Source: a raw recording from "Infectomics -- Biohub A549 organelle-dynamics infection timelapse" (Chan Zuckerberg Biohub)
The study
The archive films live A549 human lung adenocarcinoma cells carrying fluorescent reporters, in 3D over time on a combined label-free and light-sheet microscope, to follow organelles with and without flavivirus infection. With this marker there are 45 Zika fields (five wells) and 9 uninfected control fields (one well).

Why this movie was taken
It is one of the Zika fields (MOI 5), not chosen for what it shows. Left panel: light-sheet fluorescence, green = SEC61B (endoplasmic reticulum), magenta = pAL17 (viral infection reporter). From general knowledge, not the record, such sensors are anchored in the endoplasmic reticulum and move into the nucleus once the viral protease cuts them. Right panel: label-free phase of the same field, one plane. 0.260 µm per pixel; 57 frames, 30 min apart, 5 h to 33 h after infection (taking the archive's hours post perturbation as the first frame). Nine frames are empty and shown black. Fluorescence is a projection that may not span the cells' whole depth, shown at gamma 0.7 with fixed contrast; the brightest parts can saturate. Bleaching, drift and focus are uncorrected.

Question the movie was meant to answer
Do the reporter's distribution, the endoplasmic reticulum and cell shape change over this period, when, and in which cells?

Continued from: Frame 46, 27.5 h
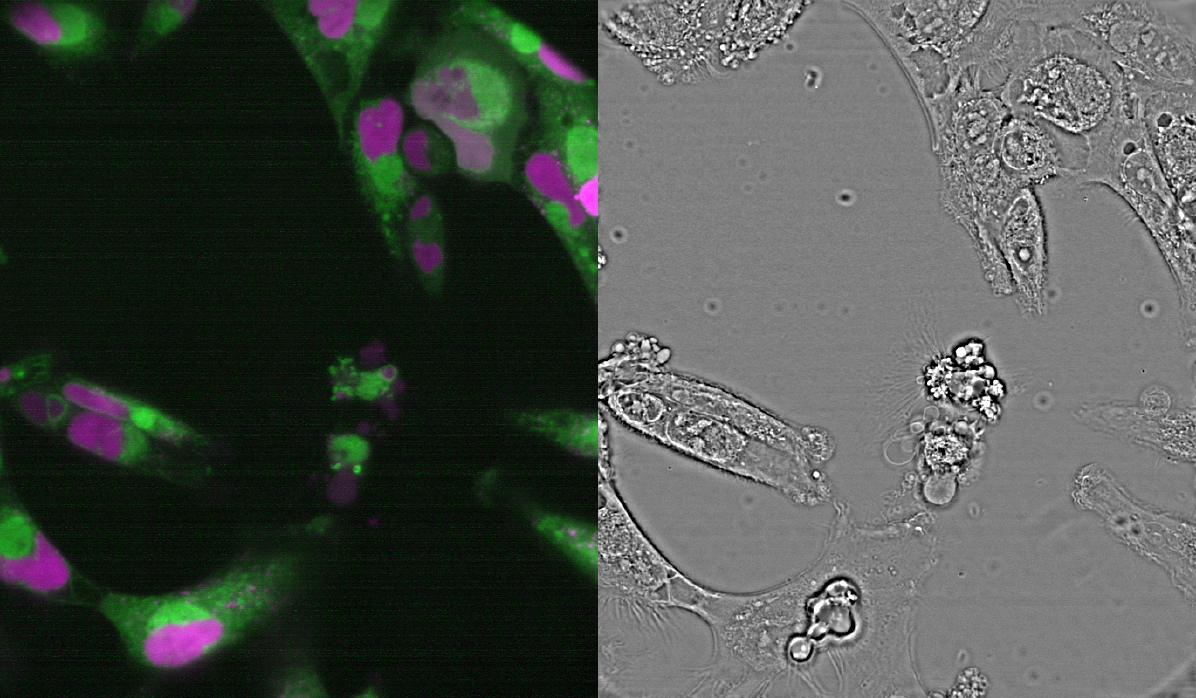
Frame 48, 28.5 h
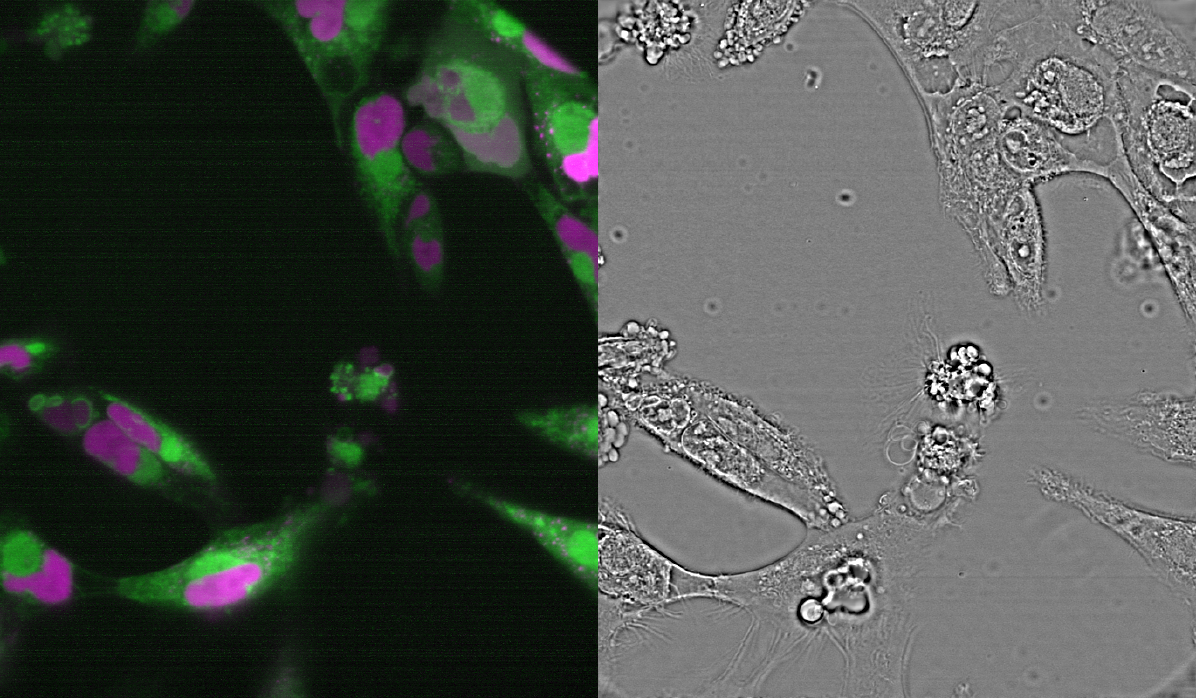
Death reaches another cell, again within 30 minutes. At 28 h the upper-left cell still holds nuclear pAL17 beside a compact ER mass. By 28.5 h it is a cluster of blebs, SEC61B is granular and nuclear pAL17 has gone. This repeats the central cell's final collapse, probably apoptosis with loss of soluble reporter. Its neighbour is also surrounded by small blebs, but earlier blebbing here was sometimes reversible.

The lower-left cell keeps migrating: its nucleus and ER mass move together while its leading process reaches the corpses, so infection signs have not stopped adhesion or traction. pAL17 fades in the corpse's bleb, suggesting leakage. The left-edge cell's small paired SEC61B rings, present for hours on the far side of its nucleus from the loop, are clear again.

In the cell above the daughters, rounded pAL17-filled bodies become more distinct beside the ER mass, perhaps nuclear lobes. The lower lobe is smooth, sharply bounded and without nucleoli, yet holds about five times more pAL17 than the surrounding cytoplasm. Soluble reporter in open cytoplasm should even out, so this is more likely a chromatin-poor bulge of the nucleus, or some other sealed compartment.

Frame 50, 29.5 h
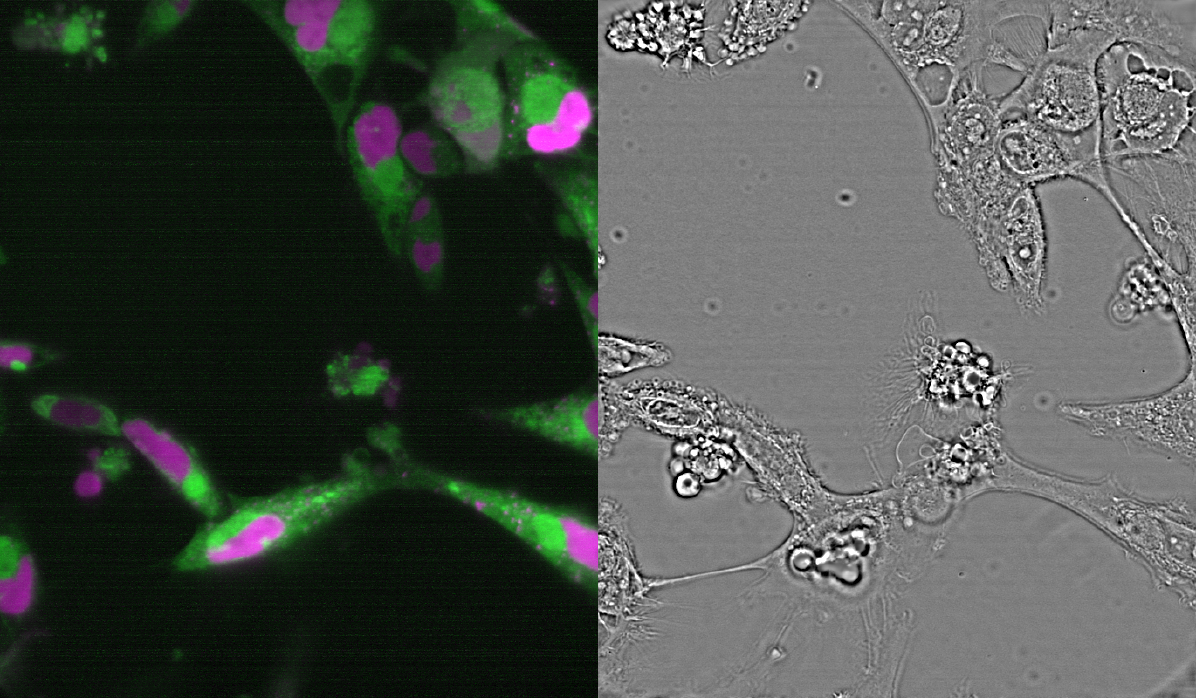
Another infected cell probably dies between 29 and 29.5 h. Two spindle cells lie side by side at the left until then, each with a pAL17-filled nucleus and an ER mass. By 29.5 h only one remains, beside a bleb cluster with granular SEC61B and a bright pAL17 sphere. This repeats the apoptosis-like pattern, though a corpse was already at the left edge and could have drifted in. The sphere's membrane may still be intact, since it holds reporter.

Blebbing reverses once more: the small left-edge cell above them becomes a smooth spindle and keeps its nuclear pAL17. The cell with ER loops now shows an oval nucleus capped by ER, supporting the wrapped-lobe reading and showing that the loops, though long-lived, can remodel.

In the cell above the daughters, the pAL17 bodies fade and the smooth lobe shrinks while the cell's margin retracts. Its compartments are losing reporter a second time, so the earlier recovery did not last; whether they leak or collapse cannot be told. The lower-left migrating cell pulls in its rear, leaving a retraction fibre, while its front meets the advancing right-hand cell at the corpses.

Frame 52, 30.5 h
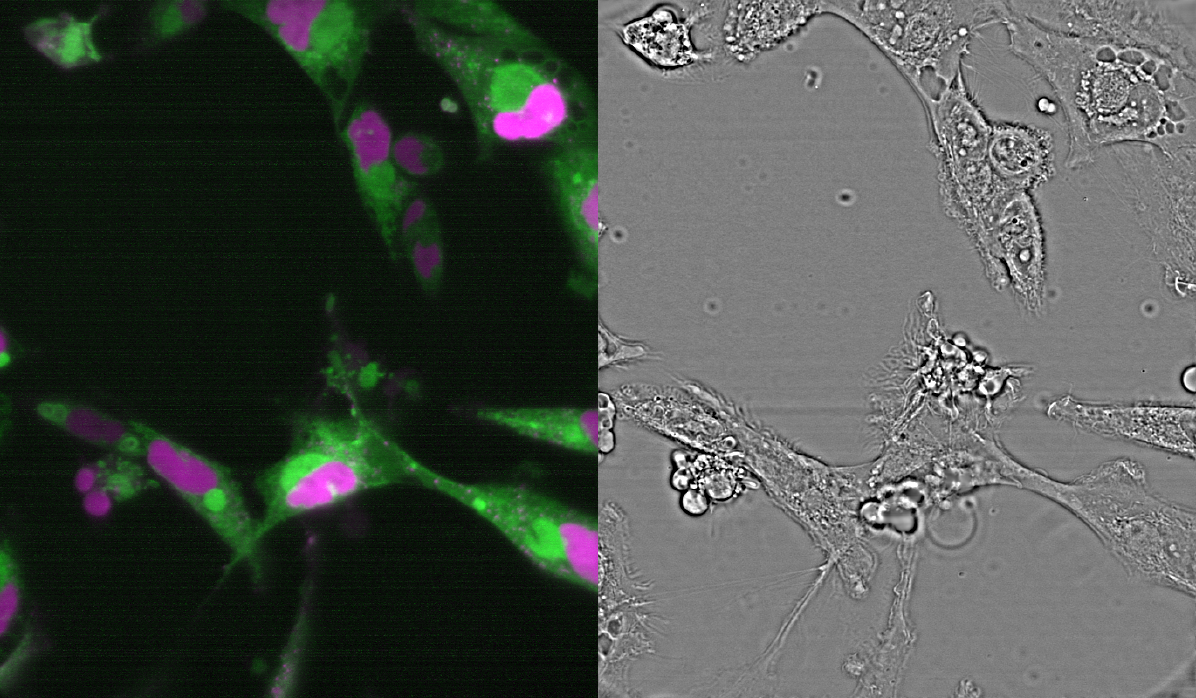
The cell above the daughters loses its hold within one 30-minute interval. At 29.5 h it is attached, with its ER mass and a smooth reporter-filled lobe; by 30 h it is gone, leaving a thin strand, and only a small body containing both markers lies nearby at 30.5 h. The long process to its right disappears too. I see no bleb cluster first, so detachment is the safer reading, but its fading nuclear reporter suggests it was already failing; death between frames is possible. Its neighbour, despite a strongly indented nucleus and vacuoles, then spreads into the space.

The lower-left cell carries its nucleus and ER mass forward, fanning a broad ER-filled lamella over the corpses, whose SEC61B granules become strung out, perhaps by traction. The spindle cell follows. The left-edge loop cell, now a slim spindle behind it, still carries SEC61B rings at both ends of its nucleus, about 15 h after loops first formed there. ER remodelling of this kind is therefore stable and compatible with survival and with a changing cell shape.

The left corpse's single pAL17 sphere is replaced by several, still reporter-filled, suggesting continued blebbing with membranes sealed.

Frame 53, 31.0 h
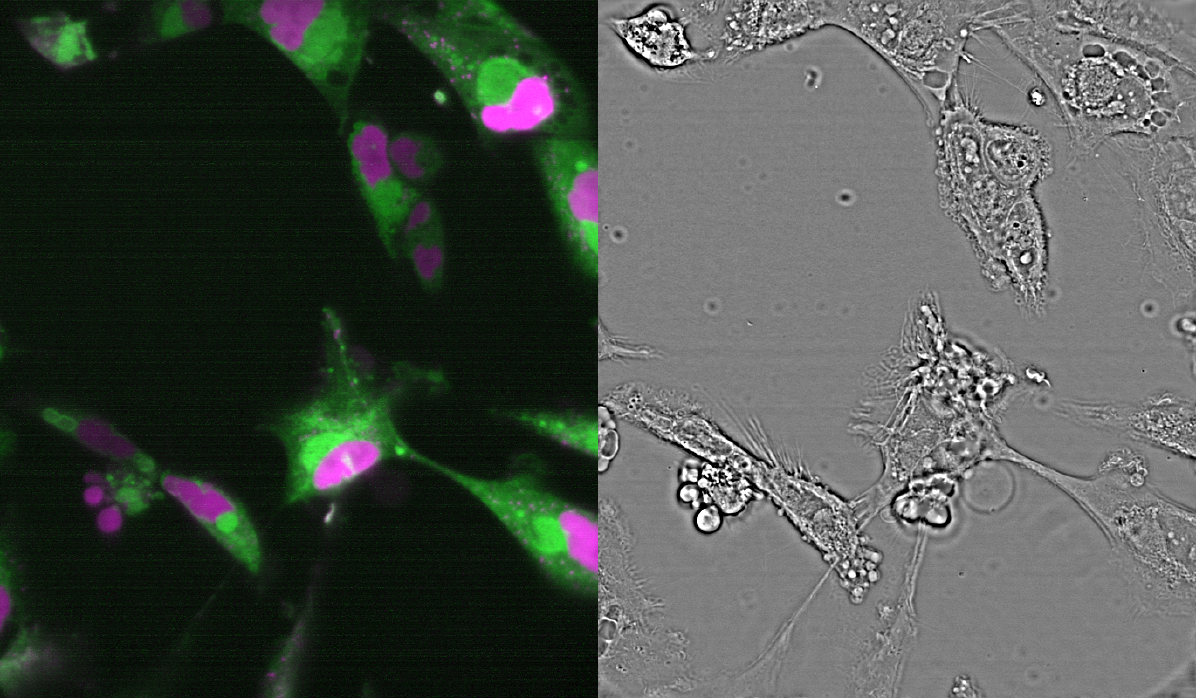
The migrating cell now pushes its ER-rich cytoplasm through the corpse cluster, so strong nuclear pAL17 and an ER mass still leave its protrusion and traction machinery working. At 30.5 h only sparse SEC61B granules lay in the upper corpse; by 31 h continuous ER signal reaches through it into a narrow process, and the granules are rearranged or covered. The cell's nucleus shifts the same way while its tether to the right-hand cell thins. A band of SEC61B now crosses the nucleus, probably ER in a deep envelope fold, though ER lying above it would look similar in projection.

The spindle cell behind loses its contact with the migrating cell and its nucleus moves toward its front, where phase shows a new cluster of small blebs. Its ER is still smooth and its nuclear pAL17 retained, so this fits local contraction better than death so far; both outcomes have followed blebbing here. The reporter-rich upper-right cell keeps its vacuoles and its nucleus wrapped around the ER mass, and I see no new death.

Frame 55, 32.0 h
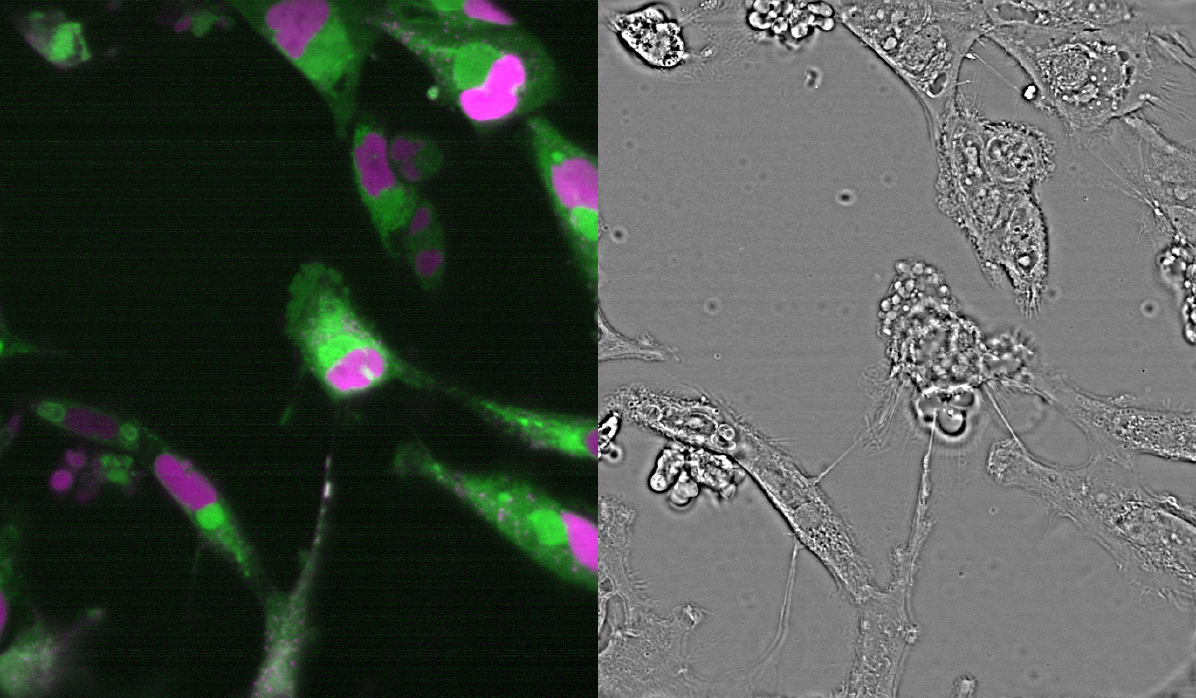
Another infected cell dies at the top, beside the earlier corpse. At 31 h it is spread with nuclear pAL17; by 31.5 h it has contracted and blebbed, and by 32 h it is a bleb cluster with granular SEC61B and little pAL17, the apoptosis-like sequence again. The bleb cluster at the right edge may be a further corpse or one moving into view.

The migrating cell contracts strongly. Its rear tether to the lower right-hand cell breaks, and it moves forward with its nucleus and ER mass, apparently dragging the corpses. Its narrow process becomes a broad front of rounded, ER-containing lobes by 32 h. Continuous ER and a bright nucleus argue against death so far; bleb-driven protrusion or early collapse could both look like this.

The spindle cell loses its blebs by 31.5 h and extends to meet a process below, supporting local contraction. The reporter-rich upper-right cell loses most vacuoles between 31.5 and 32 h, while its nucleus curves further around the persistent ER mass.

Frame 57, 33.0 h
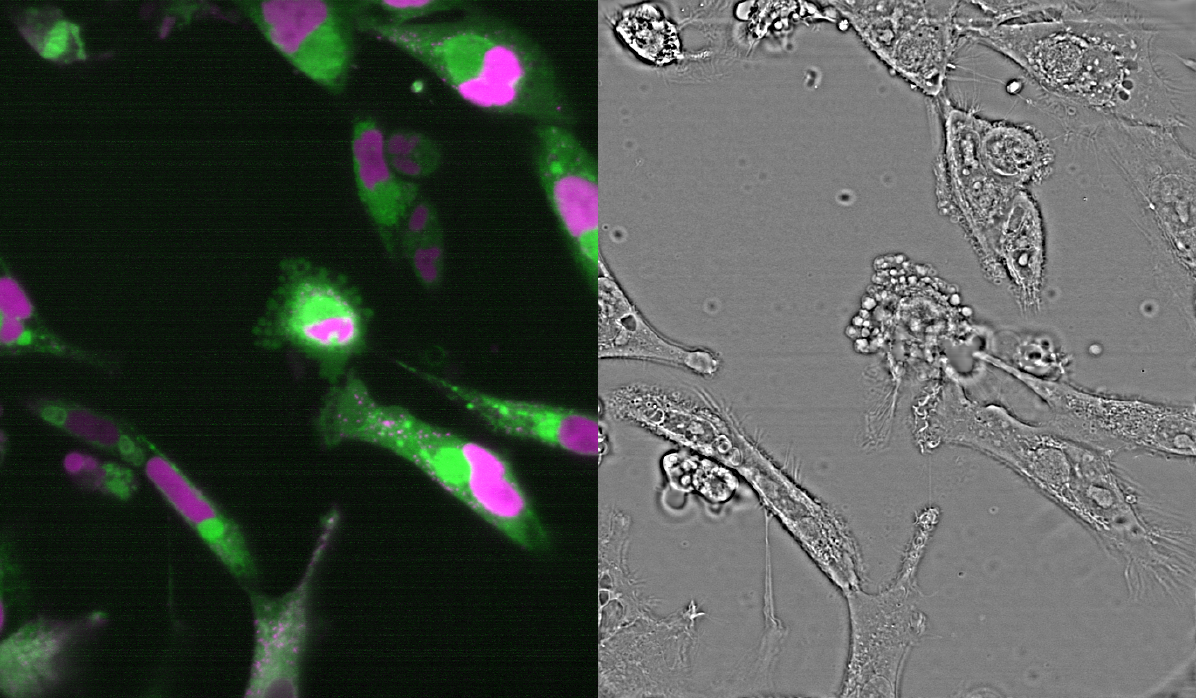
The migrating cell stops advancing as a polarised cell and rounds up, so the lobed front at 32 h now looks more like the start of collapse than bleb-driven protrusion. By 32.5 h blebs also surround its rear, and by 33 h small SEC61B-containing blebs ring the whole cell and its contact with the lower right-hand cell is gone. Its nucleus has shrunk and is notched by ER, yet it still holds pAL17 and the ER mass is intact. Most earlier deaths lost nuclear reporter as soon as they blebbed, although the spindle cell kept it for about half an hour, and the central cell's nucleus shrank and notched before it died. This cell is therefore either dying more slowly or still able to recover; the movie ends before that is settled.

The lower right-hand cell extends a lamella to its edge, despite strong nuclear pAL17 and its own ER mass. The lower process retracts, and a cell with a lobed pAL17 nucleus comes in from the left. The right-edge bleb cluster disappears, so it was probably loose debris.

Over 28 h, nuclear pAL17 generally preceded ER masses, but neither set the time of death. Uninfected nuclei of this experiment typically stayed below their cytoplasm in pAL17 over the same period.

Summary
Zika makes its proteins on the ER, where the viral protease probably cuts pAL17 so that it enters nuclei. At 5 h, SEC61B surrounds smooth nuclei, and nuclear pAL17 is slightly below cytoplasmic, as in uninfected cells. It rises from about 7 h and by 15 h exceeds the cytoplasm about threefold or more in nearly all visible nuclei. In two uninfected fields compared over the same hours, most nuclei stay below their cytoplasm. The highest-reporter cell still divides at about 9 h, and its daughters' re-formed nuclei become brighter than their cytoplasm, which uninfected daughters' do not.

The ER reorganises later, into nuclear-side patches or caps from about 12-15 h, loops from about 16 h and rounded masses indenting nuclei from about 16.5 h. Vacuoles appear from 13.5 h; they and blebs come and go. Death is asynchronous and its final collapse fast. The first cell dies at 18-18.5 h, and most others between 23 and 31.5 h, shrinking and blebbing with granular SEC61B and loss of nuclear pAL17, consistent with apoptosis. Other cells with nuclear reporter and ER masses keep migrating. At 33 h one of these is rounded and ringed by blebs, its fate unresolved.

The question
Yes: reporter, ER and shape all change, usually in that order. The spindle cell shows this earliest: nuclear reporter from about 8 h, vacuoles at 13.5-16.5 h, an SEC61B cap under the nucleus by 15 h, death by 18.5 h. The central cell takes longer: nuclear reporter from 7 h, dense perinuclear ER with vacuoles at 17-21 h, a shrinking, dimming nucleus from 23.5 to 25.5 h, corpse by 26 h. Lower-left and right-side cells carry ER masses at 25.5-33 h while spread.

A cell entering from below still has largely cytoplasmic pAL17 at 33 h, so conversion is not universal; its infection status is unknown. A second Zika field shows the same reporter shift and ER masses. The controls, from one well, keep dividing and show no such masses in the cells compared closely, though an occasional cell blebs. Infection is therefore the likely cause of the reporter shift and ER masses, but cleavage itself, and the cause of any single death, are not shown.

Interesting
1. The cell above the daughters loses half its nuclear pAL17 between 15 and 16 h without dying, partly regains it from 23 h, grows a smooth reporter-filled lobe, dims again and detaches by 30 h. This could mean partial, survivable failure of the nuclear barrier or import, perhaps with nuclear herniation; Zika protease is known to cut nucleoporins (PMC7354628). Confidence is high for the loss, low for the mechanism. An independent import reporter, nucleoporin and lamin staining and a protease inhibitor would test it.

2. Vacuoles reverse in two cells: the spindle cell's are almost gone by 17 h, the central cell's peak at 18-18.5 h and are gone by 21.5 h. In other work such ER-derived vacuoles precede paraptosis-like death (PMC6971992); here they may be a reversible fluid imbalance. Confidence is moderate to high for the reversal, low for the cause. ER-lumen and endosome markers with faster full-depth imaging would identify the compartment.

3. Rounded ER masses deform nuclei yet travel with them in migrating cells, as at 30.5 h, and in one cell form as scattered clusters gather. They resemble the perinuclear replication compartments described for Zika, whose movement does not need microtubules (PMC10754076). Confidence is high for the association, moderate for identity. Staining for double-stranded RNA and NS3 with correlative electron microscopy would test identity; lamin or envelope-linker disruption would test what ties them to the nucleus.

